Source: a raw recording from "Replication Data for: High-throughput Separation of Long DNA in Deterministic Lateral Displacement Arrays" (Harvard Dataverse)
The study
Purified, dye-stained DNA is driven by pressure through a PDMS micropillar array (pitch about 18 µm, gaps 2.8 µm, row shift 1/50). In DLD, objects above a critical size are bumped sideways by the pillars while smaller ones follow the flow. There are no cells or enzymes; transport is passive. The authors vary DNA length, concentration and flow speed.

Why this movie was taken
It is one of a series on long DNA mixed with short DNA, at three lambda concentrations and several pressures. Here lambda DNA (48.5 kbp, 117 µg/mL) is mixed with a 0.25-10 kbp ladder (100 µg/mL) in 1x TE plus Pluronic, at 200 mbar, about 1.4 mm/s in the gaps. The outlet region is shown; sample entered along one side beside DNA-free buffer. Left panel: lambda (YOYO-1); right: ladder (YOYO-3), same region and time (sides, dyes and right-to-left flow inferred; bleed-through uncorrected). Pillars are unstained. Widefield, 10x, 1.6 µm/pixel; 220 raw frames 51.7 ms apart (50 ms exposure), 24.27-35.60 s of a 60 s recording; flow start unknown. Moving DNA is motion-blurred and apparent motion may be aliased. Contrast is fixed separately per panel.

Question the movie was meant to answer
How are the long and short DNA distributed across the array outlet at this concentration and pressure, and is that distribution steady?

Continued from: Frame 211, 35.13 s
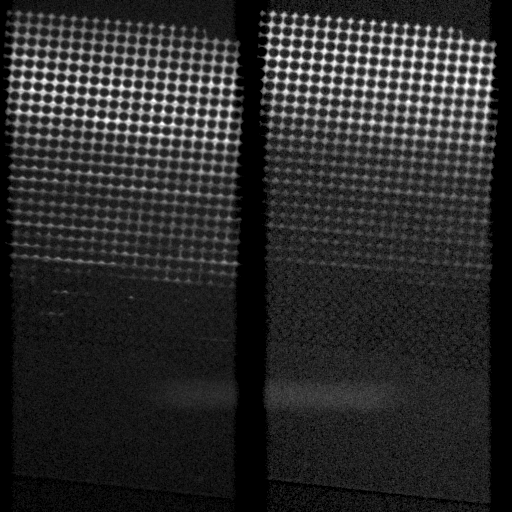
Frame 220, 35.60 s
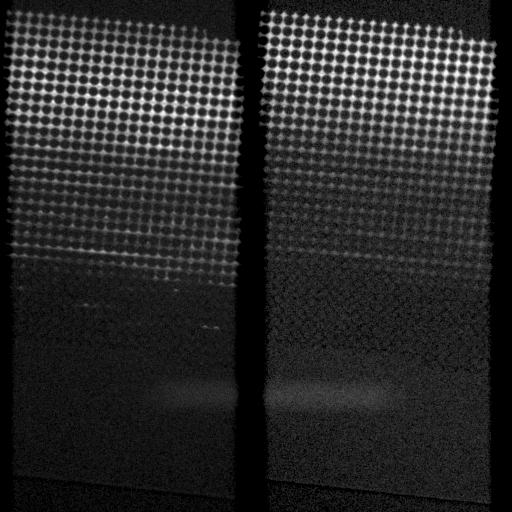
The lambda supply is still uneven as the record ends. From about 35.34 s another rise enters upstream before the last has fully drained; it extends the dense band by about half a row, and its sharp pillar-row step spreads downstream at roughly 0.5 mm/s while the older bright margin row fades. Even so the band remains narrower than usual: over the last 1.2 s its margin rows carry about 20% less lambda than before, and the ladder's margin is drawn in as well.

At the outer edge, lambda in one row runs downstream while the row beyond it drains, so the downstream limit retreats by about a row. Streaks standing in gaps persist upstream. Farther out, the compact spot keeps moving at about 0.4 mm/s, and a new object travels in its row at 0.6 mm/s.

Over these 11 s, the general arrangement persists (ladder near the wall, lambda overlapping it but reaching much farther across), but the margins never settle, and the dense band ends in a low whose length is unknown. Pulses in the outer lanes kept the same speed, about 0.9 mm/s, throughout, so a change in driving flow is not the cause. Irregular supply from upstream fits best; an elastic instability is not excluded.

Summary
Pressure-driven flow carries stained DNA passively through a tilted pillar array. Coils acting larger than the critical size should be bumped along pillar rows, while smaller ones follow the flow. At 24.27 s the ladder is densest in the rows nearest its side wall. Lambda overlaps it but peaks several rows in, with a weaker population reaching about three quarters of the way across. This arrangement lasts to 35.60 s, but delivery is uneven. Parcels repeatedly enter upstream, widen the dense band by one or two rows, often end sharply at one pillar row, and drain downstream (25.3-26.1, 26.6-27.1, 28.1-28.6, 29.7-30.3 and 30.8-31.4 s, among others). From about 34.2 s the band instead narrows to its lowest extent. The outer edge has its own history: sparse from 29.2 to 33.2 s, then wider. DNA moves at 0.5-0.65 mm/s in the dense rows but 0.85-1.0 mm/s in the outer lanes. Sparse lambda objects pass beyond the edge, a few in the last two pillar rows. The rows nearest the wall stay steady in both channels.

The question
Partly answered. Separation is incomplete: in shape, the two dense bands nearly coincide, each falling to half its peak about 11-13 rows in. They differ mainly farther out, where lambda keeps about a quarter of its peak and the ladder channel about a sixth. The distribution is steady only near the wall. Margins shift by two to three rows, and the last second is about 20% dimmer at the band's margin, so even the average is not settled over 11 s. Both channels fluctuate together, lanes change largely out of step, and outer pulses keep the same speed, so uneven concentration fits and a change in flow does not. Because displaced lambda travels faster, brightness understates its share of what leaves. Separate panel contrasts prevent comparison of amounts, and flow start is unknown.

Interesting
First, the surges are clear but not rhythmic: the band's width loses memory within about 0.3 s and shows no recurrence near 1 s. In companion recordings at 500 and 3000 mbar the core fluctuates by a similar 7-13% and faster, as carried-along unevenness would. Elastic fluctuations in other arrays grow with flow rate (PMC10893274), so irregular supply is favoured with moderate confidence, although exposure blur may hide growth at high speed. Imaging inlet, mid-array and outlet together would test it.

Second, lambda snags. A U spanning two pillar pitches holds for over a second (31.5-33.0 s), and streaks in the gaps between rows stand still for 0.1-0.7 s while lane DNA runs past. They mark capture more than exchange between lanes. The U and streaks of 60 µm or more exceed one lambda contour, so they may be entangled clumps or cohesive-end concatemers. Brief heating and quick cooling before loading, with short-exposure, high-magnification imaging, would test this.

Third, ladder-channel copies are 0.4-0.65 of the lambda change in lanes and the dense band but only about 0.15-0.25 for isolated objects. Fixed bleed-through cannot give both, so ladder DNA, or transferred dye, probably travels with lambda; isolated objects might also differ in staining. Single-dye controls would separate these.

